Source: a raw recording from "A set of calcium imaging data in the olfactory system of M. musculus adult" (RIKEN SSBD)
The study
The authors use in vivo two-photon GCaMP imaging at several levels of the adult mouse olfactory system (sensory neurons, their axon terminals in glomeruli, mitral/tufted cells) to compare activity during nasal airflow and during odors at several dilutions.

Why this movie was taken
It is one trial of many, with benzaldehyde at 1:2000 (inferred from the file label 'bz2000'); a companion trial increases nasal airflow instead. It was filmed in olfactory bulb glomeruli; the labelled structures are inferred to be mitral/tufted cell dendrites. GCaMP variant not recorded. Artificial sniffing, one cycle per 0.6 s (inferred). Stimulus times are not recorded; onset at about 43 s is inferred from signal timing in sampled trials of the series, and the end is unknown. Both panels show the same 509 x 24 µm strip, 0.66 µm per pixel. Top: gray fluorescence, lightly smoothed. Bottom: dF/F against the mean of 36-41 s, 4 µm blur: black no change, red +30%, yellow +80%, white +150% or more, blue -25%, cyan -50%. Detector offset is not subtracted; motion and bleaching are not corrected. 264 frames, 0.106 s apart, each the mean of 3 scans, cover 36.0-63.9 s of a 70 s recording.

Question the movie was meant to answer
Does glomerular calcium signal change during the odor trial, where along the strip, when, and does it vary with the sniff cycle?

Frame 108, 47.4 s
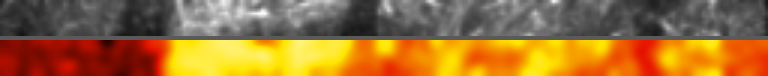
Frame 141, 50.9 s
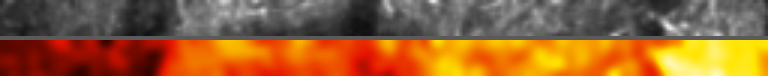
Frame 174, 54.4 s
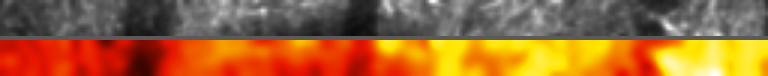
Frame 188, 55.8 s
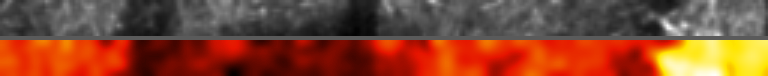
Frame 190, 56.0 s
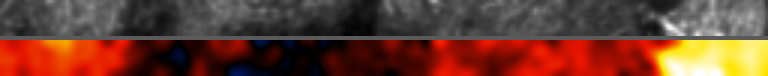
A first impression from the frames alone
An airflow-silent glomerulus builds up late and outlasts the others. Seen: the far-end sniff mean climbs from about 45% at 48 s to about 85-110% near 55-56 s, while the between-gap patch falls from about 100% to 45% and then shuts off. The far end still stands near 50% at 63.9 s and remains sniff-paced for several seconds after the shut-off. Inference: the receptor may be sensitive and see lingering odor, or the tufts may be freed as inhibition driven by their neighbours fades. A simple off response does not fit because the climb precedes the shut-off. The region slipped about 1 µm near 47 s, so focus is a live alternative for the slow level, though less so for the sniff pacing.

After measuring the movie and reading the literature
Airflow-silent glomerulus: response sags, climbs, outlasts odor
In one odor trial in one mouse's smell centre, a patch of nerve endings that ignored extra airflow answered the odor at once, sagged, climbed again over about eight seconds while one neighbour faded, and stayed raised after two neighbours switched off; the cause is untested, and odor left in the nose is the likeliest.

Everything below rests on one far-end region in one benzaldehyde trial, with one airflow trial as control. No repeat, odor trace, depth reference or terminal imaging exists, so cause is untested.

Mitral and tufted cell tufts were filmed along a strip. The question was whether an airflow-silent glomerulus builds up late and outlasts the others.

The core is there. After 47 s all 30 far-end columns climb, and none of the 174 measured elsewhere does so at that rate. The mean goes from about 0.47 to 0.9, peaks near 1.0 at 56 s and is still 0.53 at the end. The patch between the gaps falls from 1.02 to 0.36, then shuts off. In the airflow trial the far end neither rises nor pulses, while all four other regions pulse.

Three corrections matter. The far end answers as early as the middle patches, peaks at 44.2 s, sags by half, then climbs. The left end, which responds to airflow, also stays up, so the far end outlasts two of three. The nearer patch hardly fades.

Focus is unlikely but not excluded. The half-micron slip ends at about 48 s, just before the climb, and the strip is then laterally steady. The gap and the between-gap patch return to baseline brightness, and the far end's sniff pulses grow with its mean. Against this, the left end also rises slightly, the far-end map at 46-47 s does not match baseline, and depth was not measured.

What drives the climb? Disinhibition is tempting because the far end pulses later than the nearer patch in 13 of 13 cycles, by about 0.23 s. But once slow trends are removed its cycle means do not mirror its neighbours (only 14 cycles), and apart from a brief bump it falls when they stop. Facilitating excitatory input is simpler: facilitating, biphasic and slowly returning glomeruli are published for such tufts (PMC8059884).

What sustains the tail? It declines over many seconds against 0.3 s for the neighbours, so it is not the indicator. It still pulses in 11 of 12 cycles, at the sniff rate only, with a later phase than during odor, and the pulsing survives removal of lateral motion. In a place that ignores airflow this favours residual odorant, as noted in a similar preparation (PMC6597857). However, the nearer patch shows a weak lock at the same phase (p = 0.04), which could be residual odor or shared signal, and sniff-gated self-sustained firing remains possible.

My reading: probably ordinary diversity of glomerular dynamics, made more telling by the airflow-silent control. Masking by airflow-driven neighbours is not excluded but has little support. The probable source paper could not be read.

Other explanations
1. Release from inhibition as neighbours fade (~15% as main cause of the climb). For: raw correlation with P1 -0.93, brief rise to 1.01 as neighbours stop, pulses lagging the neighbours in 13/13 cycles. Against: any two opposite trends correlate; detrended r = 0.16 (P1) and 0.10 (P2), n = 14 cycles, low power; nearer P2 barely fades; the far end falls within 1 s of the neighbours stopping, though odor was removed then too.
2. Focus or motion (~9% as main cause). For: slip at 46-48 s with the climb just after; small rise at the left end as well; far-end map at 46-47 s differs from baseline (r 0.04); sharpness in the far end rises 0.096 to 0.14. Against: position stable over 48-55 s; P1 and gap brightness return to baseline after offset (0.319/0.319; 0.161 to 0.165-0.171); sniff amplitude grows. Depth was never measured.
3. Self-sustained post-odor firing (~18% for the tail). For: slow tail, known in the literature by citation. Against: does not explain the climb; pulsing persists.
4. Pure off response: excluded as sole cause, since the climb precedes shut-off; an added offset bump at 56 s (0.89 to 1.01) remains.
5. Receptor-neuron recovery versus bulb facilitation: cannot be separated.

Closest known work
NEAREST, passages read: PMC8059884, glutamate and calcium imaging on mitral/tufted tufts. Same: glomeruli adapt, facilitate, are biphasic (excited then suppressed), or show 'prolonged increases that returned slowly to baseline after odorant offset'; calcium follows glutamate (r 0.87-0.90), little evidence for lateral suppression. Left as new: these features in one glomerulus over a 12 s odor, with an airflow-silent control and a sniff phase nearly opposite to its neighbour, n = 1.
PMC6597857 (passages read): artificial inhalation; transients just after odor ascribed to incomplete clearance in front of or inside the nasal cavity. Same idea for the tail; no climb.
PMC8474650 (passages read): mitral/tufted glomeruli adapt to different degrees; no airflow test.
PMC6768483 (passages read): regionally slower sensory input, clean-air versus odor comparison.
PMC3610170 (passages read): sniff-linked mitral/tufted glomerular signals, habituation.
PMC3761593 (odor after-image): could not be opened; citation only.
PMC6397952 (concentration change coding): abstract only.

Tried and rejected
Linear disinhibition: detrended cycle correlation near zero, n = 14, low power. Lateral drift: stable over 48-55 s. Lateral sniff motion as source of the post-offset pulsing: brightness lock survives regression. Chance lock: absent before odor, in the airflow movie, and at ten other frequencies. Shared brightness change: the gap at x 350-375 and the septum at x 130-155 fall while the far end climbs. Indicator kinetics. Unique persistence: rejected, the left end stays up. Raw gray dF/F: inflated by the display black level; color-decoded values used. Processing of the raw data: three-scan averaging (0.106 s), 4 um blur and a fixed color scale cannot make an 8 s climb confined to one end. The fixed 36-41 s baseline without motion correction could bias levels after the slip; the unsubtracted detector offset scales dF/F down. Only 36-63.9 s is shown, so return to baseline is unseen.

